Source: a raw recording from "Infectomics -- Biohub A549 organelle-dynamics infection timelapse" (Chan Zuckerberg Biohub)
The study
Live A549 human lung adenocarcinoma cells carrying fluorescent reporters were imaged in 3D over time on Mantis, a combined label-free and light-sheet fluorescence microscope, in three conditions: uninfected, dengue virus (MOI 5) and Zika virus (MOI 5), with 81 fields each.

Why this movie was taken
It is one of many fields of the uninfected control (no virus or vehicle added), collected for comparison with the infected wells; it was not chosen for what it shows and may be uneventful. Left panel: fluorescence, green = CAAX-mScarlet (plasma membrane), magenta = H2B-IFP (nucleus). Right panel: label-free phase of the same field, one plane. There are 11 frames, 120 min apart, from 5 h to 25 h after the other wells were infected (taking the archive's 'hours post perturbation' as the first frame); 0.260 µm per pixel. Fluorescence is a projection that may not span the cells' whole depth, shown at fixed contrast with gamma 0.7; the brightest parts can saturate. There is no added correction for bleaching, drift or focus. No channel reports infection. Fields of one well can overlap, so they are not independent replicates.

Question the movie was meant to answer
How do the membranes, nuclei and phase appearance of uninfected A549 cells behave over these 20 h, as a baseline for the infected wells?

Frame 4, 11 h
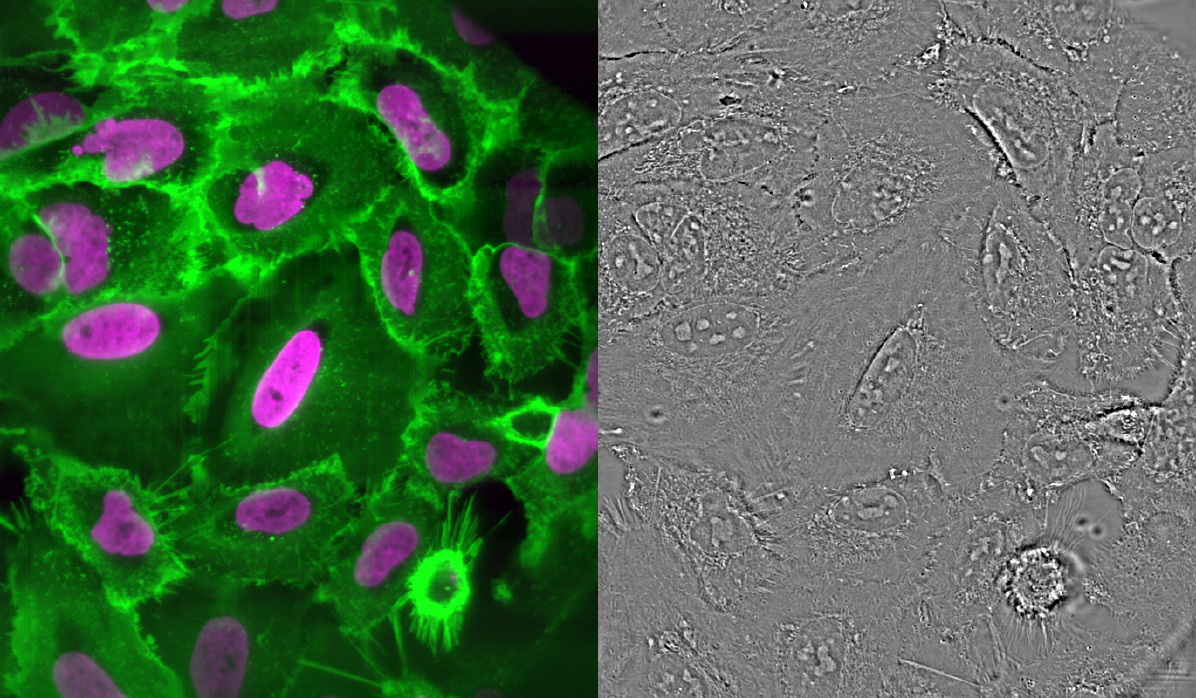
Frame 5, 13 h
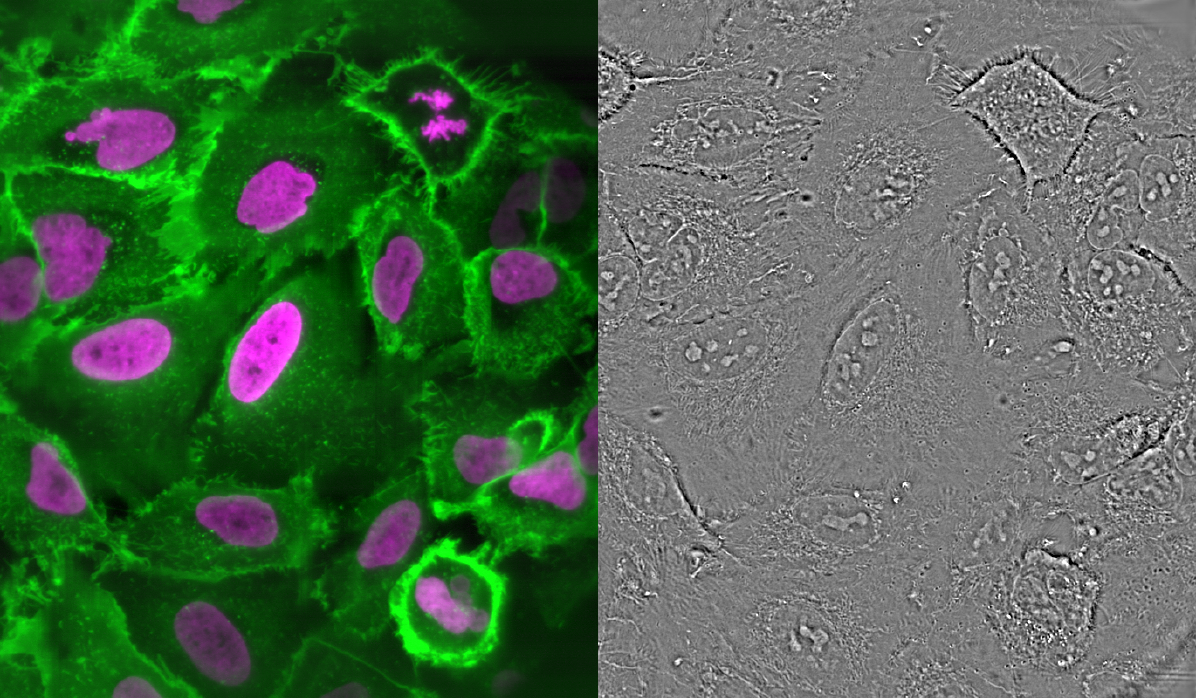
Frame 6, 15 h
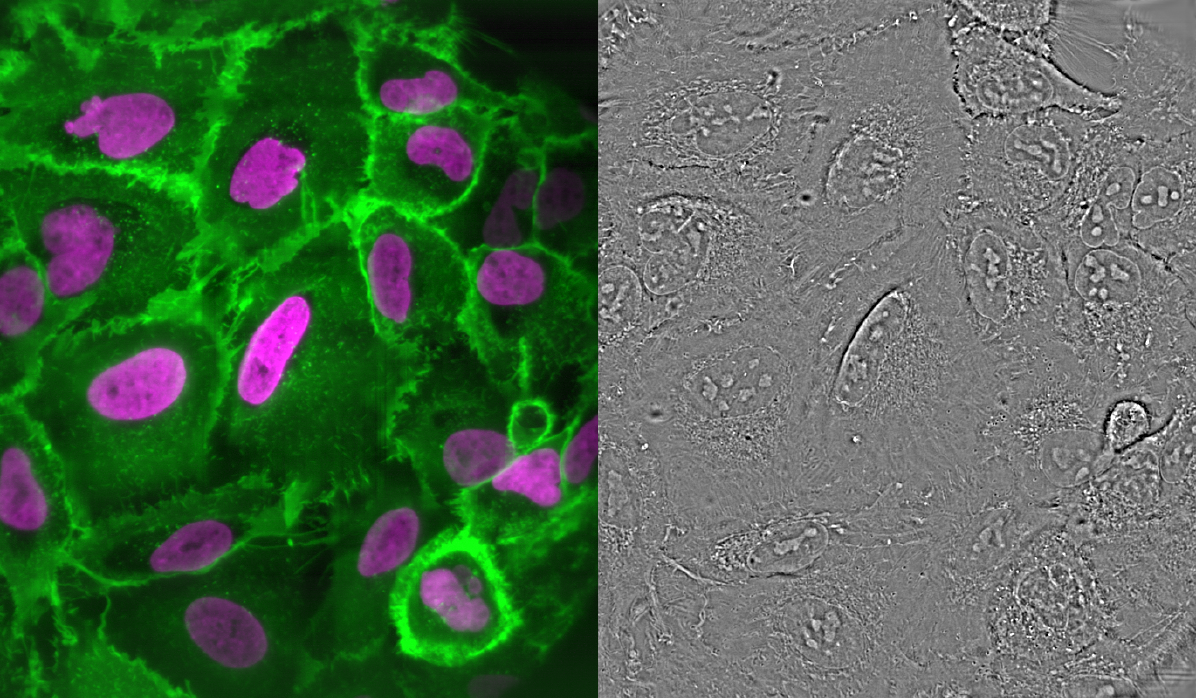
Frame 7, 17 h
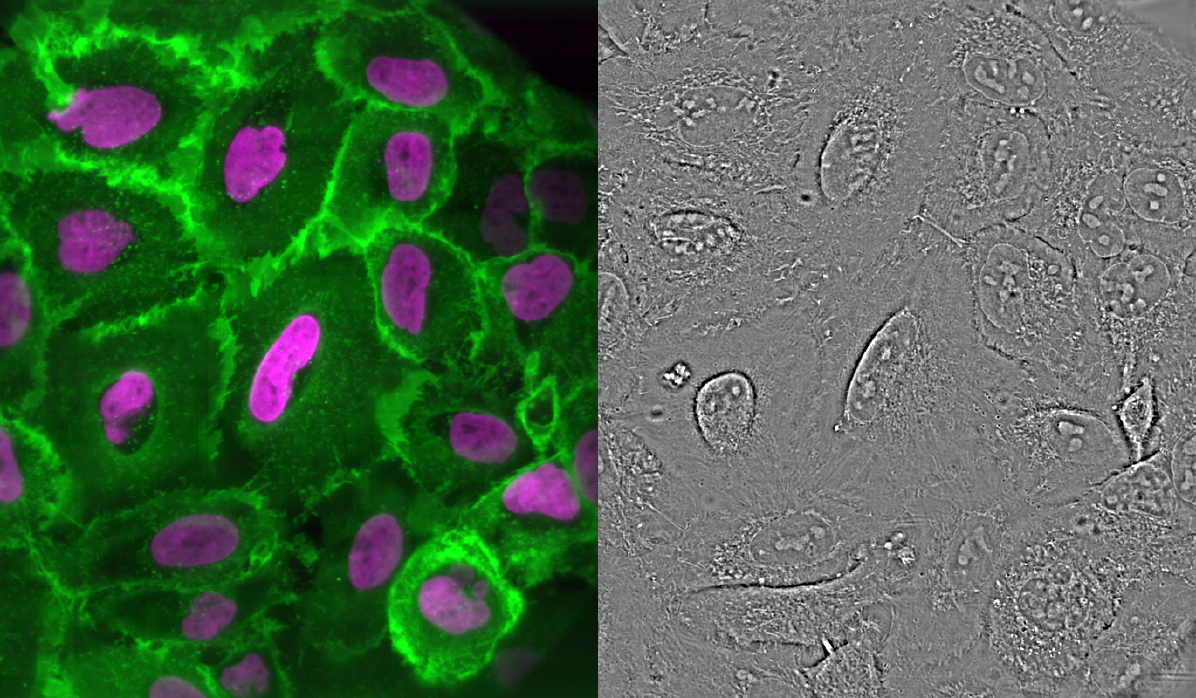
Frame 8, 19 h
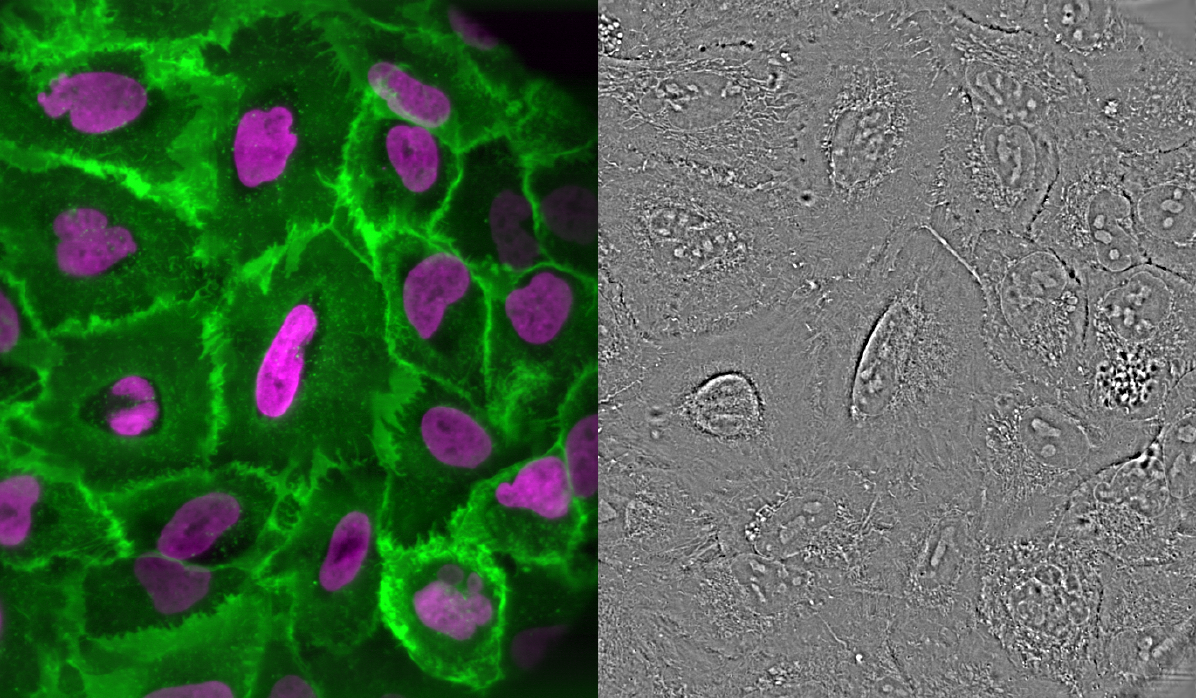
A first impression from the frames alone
Cell survives at least 12 h with a lobed nucleus whose pale round H2B bodies become more numerous or more distinct. Seen: the nucleus is a smooth oval through 9 h and the cell is rounded with almost no visible H2B at 11 h. At 13 h it has a lobed H2B mass with a few pale round bodies, and the cluster of bodies is more conspicuous at 19-25 h. The cell stays rounder than its neighbours and does not fragment. Inference: mitotic slippage or missegregation produced a micronucleated cell. The later increase in bodies is not explained by one faulty mitosis and could mean late blebbing or splitting of the main nucleus, growth of micronuclei by import, or a change in viewing depth. The low H2B in the bodies could reflect little or loosely packed chromatin.

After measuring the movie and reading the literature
Cell keeps pale micronuclei for 12 hours
One uninfected lung cancer cell that rounded up, apparently to divide, came back with a lobed nucleus and two pale satellite bodies that could be followed in all seven frames over the next 12 hours.

The tests that would settle this (3D stacks, lamin or import marker, DNA stain, faster sampling) cannot be run on these files. What follows is one cell in one movie.

Until 9 h its nucleus is a smooth oval (solidity about 0.98). At 11 h the cell is a ball on retraction fibres with almost no H2B in the projection. A rounding cell in another field likewise shows only a small H2B spot two hours before two daughter-like nuclei appear there, so chromatin outside the projected depth is a reasonable reading. At 13 h the cell has a lobed nucleus and satellites, and it stays intact to 25 h.

The first reader thought the pale bodies might multiply. Viewed in H2B alone, a large pale body (A), a smaller one (B) and a joined lobe (C) can be traced in all seven frames, least surely at 13-15 h where they overlap. They become easier to tell apart as the nuclear complex spreads from 227 to about 300 µm². A projection could produce exactly this apparent increase. A's H2B relative to the main mass stays at 0.21-0.24.

Not everything is constant. C's relative level rises after 13 h, its notch appears at 19-21 h but not on the lines used at 23-25 h, and modest growth of A is not excluded. Absolute brightness of A and the main mass fell by nearly half, more than the field's fading. The one other pale body measured, in another field, dimmed from 0.35 to 0.12 of its nucleus, so A's constancy should not be generalised.

A is several times brighter in H2B than cytoplasm, so it is unlikely to be a vacuole. Micronuclei or buds from a faulty mitosis are the best explanation; mitosis itself was not seen. The cell kept 0.81 of its projected H2B, against about 0.6 for each daughter of one normal-looking division, but those daughters summed to 1.18 and projected mass is unstable. Slippage, failed cytokinesis and unequal division are not separated.

Pale satellites occur in two of four other uninfected fields of the same well, which may overlap. The record has no paper. The nearest paper, PMC2851613, already reports micronuclei that form just after mitosis, persist up to a cell cycle and, from lagging chromatids, have relaxed chromatin; PMC7502055 reports that most persist unaltered. Only an example in untreated A549 cells is added. As a baseline, lobed nuclei with pale H2B bodies occur in this uninfected well, so their presence alone is not evidence of infection.

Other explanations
1. Late interphase blebbing or splitting: about 10% for C, under 5% for A and B. For: C/main dip at 19-21 h. Against: C is already a bump at 13 h, and the dip is not seen at 23-25 h on the lines used.
2. Micronuclear growth by import: about 10% as a contribution. For: A's area 29 to 36 µm² from 17 to 25 h. Against: not monotonic (28 at 23 h), relative H2B flat, whole nucleus also flattening.
3. Viewing depth or flattening explains the apparent increase in bodies: about 80%, compatible with the main explanation. For: footprint grows, bodies overlap at 13-15 h. Not proved without 3D.
4. Cytoplasmic vacuoles: about 3%. For: A is darker in CAAX at times. Against: H2B about 6-10 times cytoplasm, sharp round edge.
5. Apoptosis or engulfed debris: about 5%. Against: no fragmentation or shrinkage over 12 h, and the cell re-spreads. Engulfment is not formally excluded.
6. Wrong cell linked across a 2 h gap: about 5%. Against: same place, same strong CAAX, only candidate.

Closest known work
Nearest: PMC2851613 (opened at keyword passages), HeLa H2B-GFP time-lapse, hydroxyurea and untreated. Same: micronuclei appear straight after mitosis and are stably maintained for up to one cell cycle; lagging-chromatid micronuclei have more relaxed chromatin, judged by lower H2B, than the main nucleus; buds also form in interphase. Differs: HeLa, mainly hydroxyurea stress, lamin stained. What is left as new: only an instance in untreated A549 cells; no new phenomenon.
PMC7502055 (opened at keyword passages): HeLa-H2B-GFP, 96 h; most micronuclei persist without alteration. Differs: etoposide, with untreated micronucleated controls.
PMC8035210 (opened at keyword passages): tracking of newborn cells with micronucleated, multinucleated or misshapen nuclei after mitotic error. Differs: CENP-E inhibitor.
PMC9968706 (abstract only): most micronuclei persist or reincorporate in HeLa H2B-GFP after genotoxic agents.
PMC12695650 (abstract only): live imaging of spontaneous micronucleation in near-diploid cells.

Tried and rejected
Automatic watershed of the bodies put boundaries in visibly wrong places; its per-body values are discarded. Level-set masks are usable for A at 17-25 h, and leak for B at 13, 15, 23 and 25 h, so B's areas are not used. Whole-nucleus integrated H2B as a ploidy measure was judged unreliable because a nucleus can leave the projected depth.
Against generalising A's constancy: the one comparison body measured, in field_B_2_003002, fell from 0.35 to 0.17 to 0.12 of its nucleus at 15, 19 and 21 h, so 1 of 2 bodies measured was not constant; it adjoins a nucleus already notched at 7 h.
Not run: infected-versus-uninfected frequency (one infected field opened), and any 3D or marker test.

